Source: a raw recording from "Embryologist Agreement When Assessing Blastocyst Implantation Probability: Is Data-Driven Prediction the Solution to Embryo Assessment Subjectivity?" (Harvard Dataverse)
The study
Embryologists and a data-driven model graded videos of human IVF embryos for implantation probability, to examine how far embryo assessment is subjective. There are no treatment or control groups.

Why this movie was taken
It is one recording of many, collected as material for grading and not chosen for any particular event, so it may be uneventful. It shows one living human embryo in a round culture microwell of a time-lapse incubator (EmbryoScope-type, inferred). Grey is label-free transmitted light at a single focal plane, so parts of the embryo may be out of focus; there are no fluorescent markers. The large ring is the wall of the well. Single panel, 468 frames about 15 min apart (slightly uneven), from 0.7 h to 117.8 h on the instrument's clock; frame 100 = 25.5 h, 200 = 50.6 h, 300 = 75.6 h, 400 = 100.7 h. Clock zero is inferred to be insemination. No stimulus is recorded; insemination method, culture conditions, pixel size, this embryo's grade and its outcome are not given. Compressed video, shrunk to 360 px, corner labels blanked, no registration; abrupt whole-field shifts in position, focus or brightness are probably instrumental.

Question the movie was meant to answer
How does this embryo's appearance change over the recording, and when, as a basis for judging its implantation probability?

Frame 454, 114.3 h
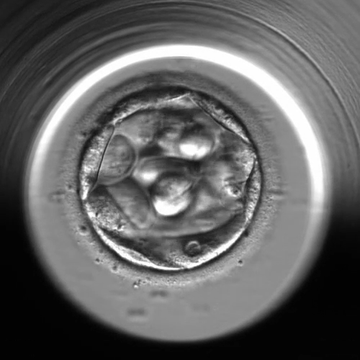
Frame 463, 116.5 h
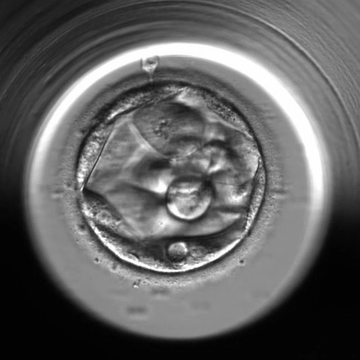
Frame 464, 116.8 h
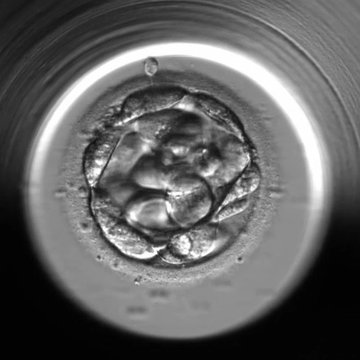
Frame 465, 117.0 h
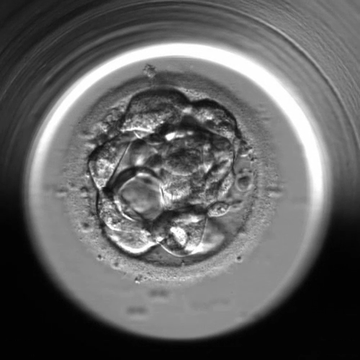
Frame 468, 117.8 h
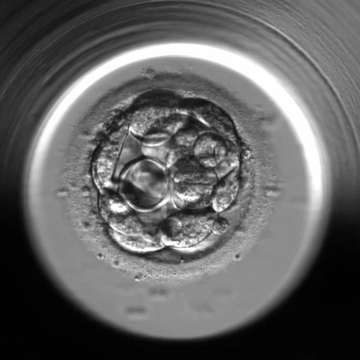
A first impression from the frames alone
A large rounded profile appears under the trophectoderm just before the blastocyst collapses. Seen: a large, smooth oval with a central cluster of granules forms beneath the top wall between about 116.0 and 116.5 h. At 116.8 h its outline is lost and the blastocyst has begun to collapse. Established: in mouse blastocysts, mitotic rounding of trophectoderm cells under high luminal pressure can break junctions and trigger collapse. Inference: the oval could be a trophectoderm cell rounding for mitosis, with the granules around its chromosomes, and its weakened junctions could be the leak. Alternatively, it is a face-on interphase cell, or the collapse itself distorted it. One coincidence does not establish cause.

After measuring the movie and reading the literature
A wall cell rounds up before blastocyst collapse
A cell in the wall of this human blastocyst takes on a large rounded outline within about 45 minutes before the blastocyst deflates; similar profiles may precede two of three contractions in other embryos, but one formed here earlier without any collapse, so cause is unproven.

First, what could not be tested: no DNA, junction or leakage marker and only one focal plane exist, so neither mitosis nor a leak can be shown. The test within reach, whether such profiles are absent without collapse, came out against a simple trigger: of two rounded wall profiles followed in this movie, one preceded collapse and one did not.

A blastocyst is a pressurised ball of cells that can deflate abruptly. Here a smooth oval with granules is clear beneath the top wall in the last two frames before collapse. It spans about 72 x 59 px, 44% of the zygote's diameter by equivalent circle. At 463 its edge beats eight same-shape placements elsewhere; at 461-462 it does not, and the template was drawn on 463. The collapse is real: the frame difference nearly triples without movement of the well, and the outer radius falls from 101.75 to 83.75 px in five frames.

The cell was not created then: part of its border and its granules are visible from about 457-458, and traces persist at 464. It probably rounded or bulged into view. A whole-field focus change is unlikely, but movement of this cell through the focal plane is possible.

Against a causal role, the left-wall profile at 448-455 looks like a cell rounding, perhaps dividing, and flattening; expansion continued from 96.0 to 101.75 px. The first large gap from the zona opens at lower right, not over the oval, though a gap need not mark the leak. A stalked body outside the zona above the top wall enlarges before the collapse and shrivels with it, another possible site of stress.

For a causal role, XVBY_597 repeats the sequence well: a rounded spotted profile condenses at the wall at 472-473 and contraction follows on that side at 474. JGCP_396 gives a possible, smaller case before its contraction at 459 and none clear before 407. That is one good and one possible case before three contractions in other embryos, found by eye and unblinded. JGCP_396 also carries wall ovals for many frames without collapse.

The record mentions none of this; the paper was not found. The nearest paper opened, PMC6334947, links human blastocyst contraction to few trophectoderm cells and says their state just before contraction is unknown. The mouse work on mitotic leakage was met only as a citation.

Verdict: a real rounding or bulging profile before collapse, mitosis possible, cause untested. The association is worth a blinded count across all 143 recordings, but these few events do not establish it.

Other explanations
(a) Mitotic rounding: about 40% that the cell was mitotic; about 20% that it was mitotic and its junctions were the leak. For: quick rounding, granules, the XVBY_597 repeat, and the left-wall sequence here that looks like a division. Against: no plate, no daughters, large size (as a sphere about 9% of egg volume, although similarly large blastomeres existed at 84-94 h), and no collapse after the left-wall event. (b) Interphase cell moving into the focal plane as the embryo expands: about 25%. For: border and granules predate the oval; only one focal plane. Against: rapid change over 461-463 while the outer radius is flat (101.75 at 460 and 463). (c) Early deformation from a collapse already starting: about 15%. For: the outline is strongest in the last frame before collapse. Against: the outer radius is still maximal at 463. (d) Stress or leak elsewhere: about 10% at the extrazonal stalked body over the top wall, which enlarges around 457-458 and shrivels at 464-466; the lower-right wall is also possible, since it detaches first. (e) Whole-field focus or handling shift: under 5%.

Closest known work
PMC6334947 (opened, passages) is nearest: human thawed blastocysts with fewer trophectoderm cells per area contract more; weak junctions presumed; the state of trophectoderm just before contraction is said to be unknown. Same: contraction in human blastocysts and proposed junction weakness. Differs: thawed embryos, nuclei at fixed times, no single-cell event before contraction in the passages read. What is left as new: an individual rounding profile in the frames before contraction, in few events.
PMC10546075, PMC11247853, PMC6993169 (opened, passages): spontaneous collapse and outcome; mechanism called unclear or pending, junction or pump failure suggested; no match for mitosis as a cause.
PMC6912163, PMC12043133 (opened, passages): mouse lumen expansion and trophectoderm sodium; no mitosis-collapse test in the passages read.
PMC6773445 (opened, reference list): cites Chan et al. 2019 Nature 'Hydraulic control of mammalian embryo size and cell fate'; from memory this is the mouse source for mitotic rounding, leak and collapse. Not found in the collection and not read: a lead only.

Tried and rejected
Mean edge contrast on the trace was contaminated by earlier structures (16-25 at frames 440-455), so it was replaced by the aligned-gradient test with 8 placements. Granule template matches before 458 are nearly fixed and high, probably other texture. The vesicle-area measure outside the zona drifts with expansion, so only its appearance is used. Shading slopes did not separate a flat cell from a sphere. My first draft said no new rounded profile preceded the JGCP_396 contractions; closer crops show small round bodies at 457, so that was withdrawn and the probability raised. A whole-field focus or position jump was rejected. Compression and downscaling could blur borders but would not make a persistent oval with granules; single-plane imaging could make a cell seem to appear by moving in depth, and 15 min sampling can hide division.

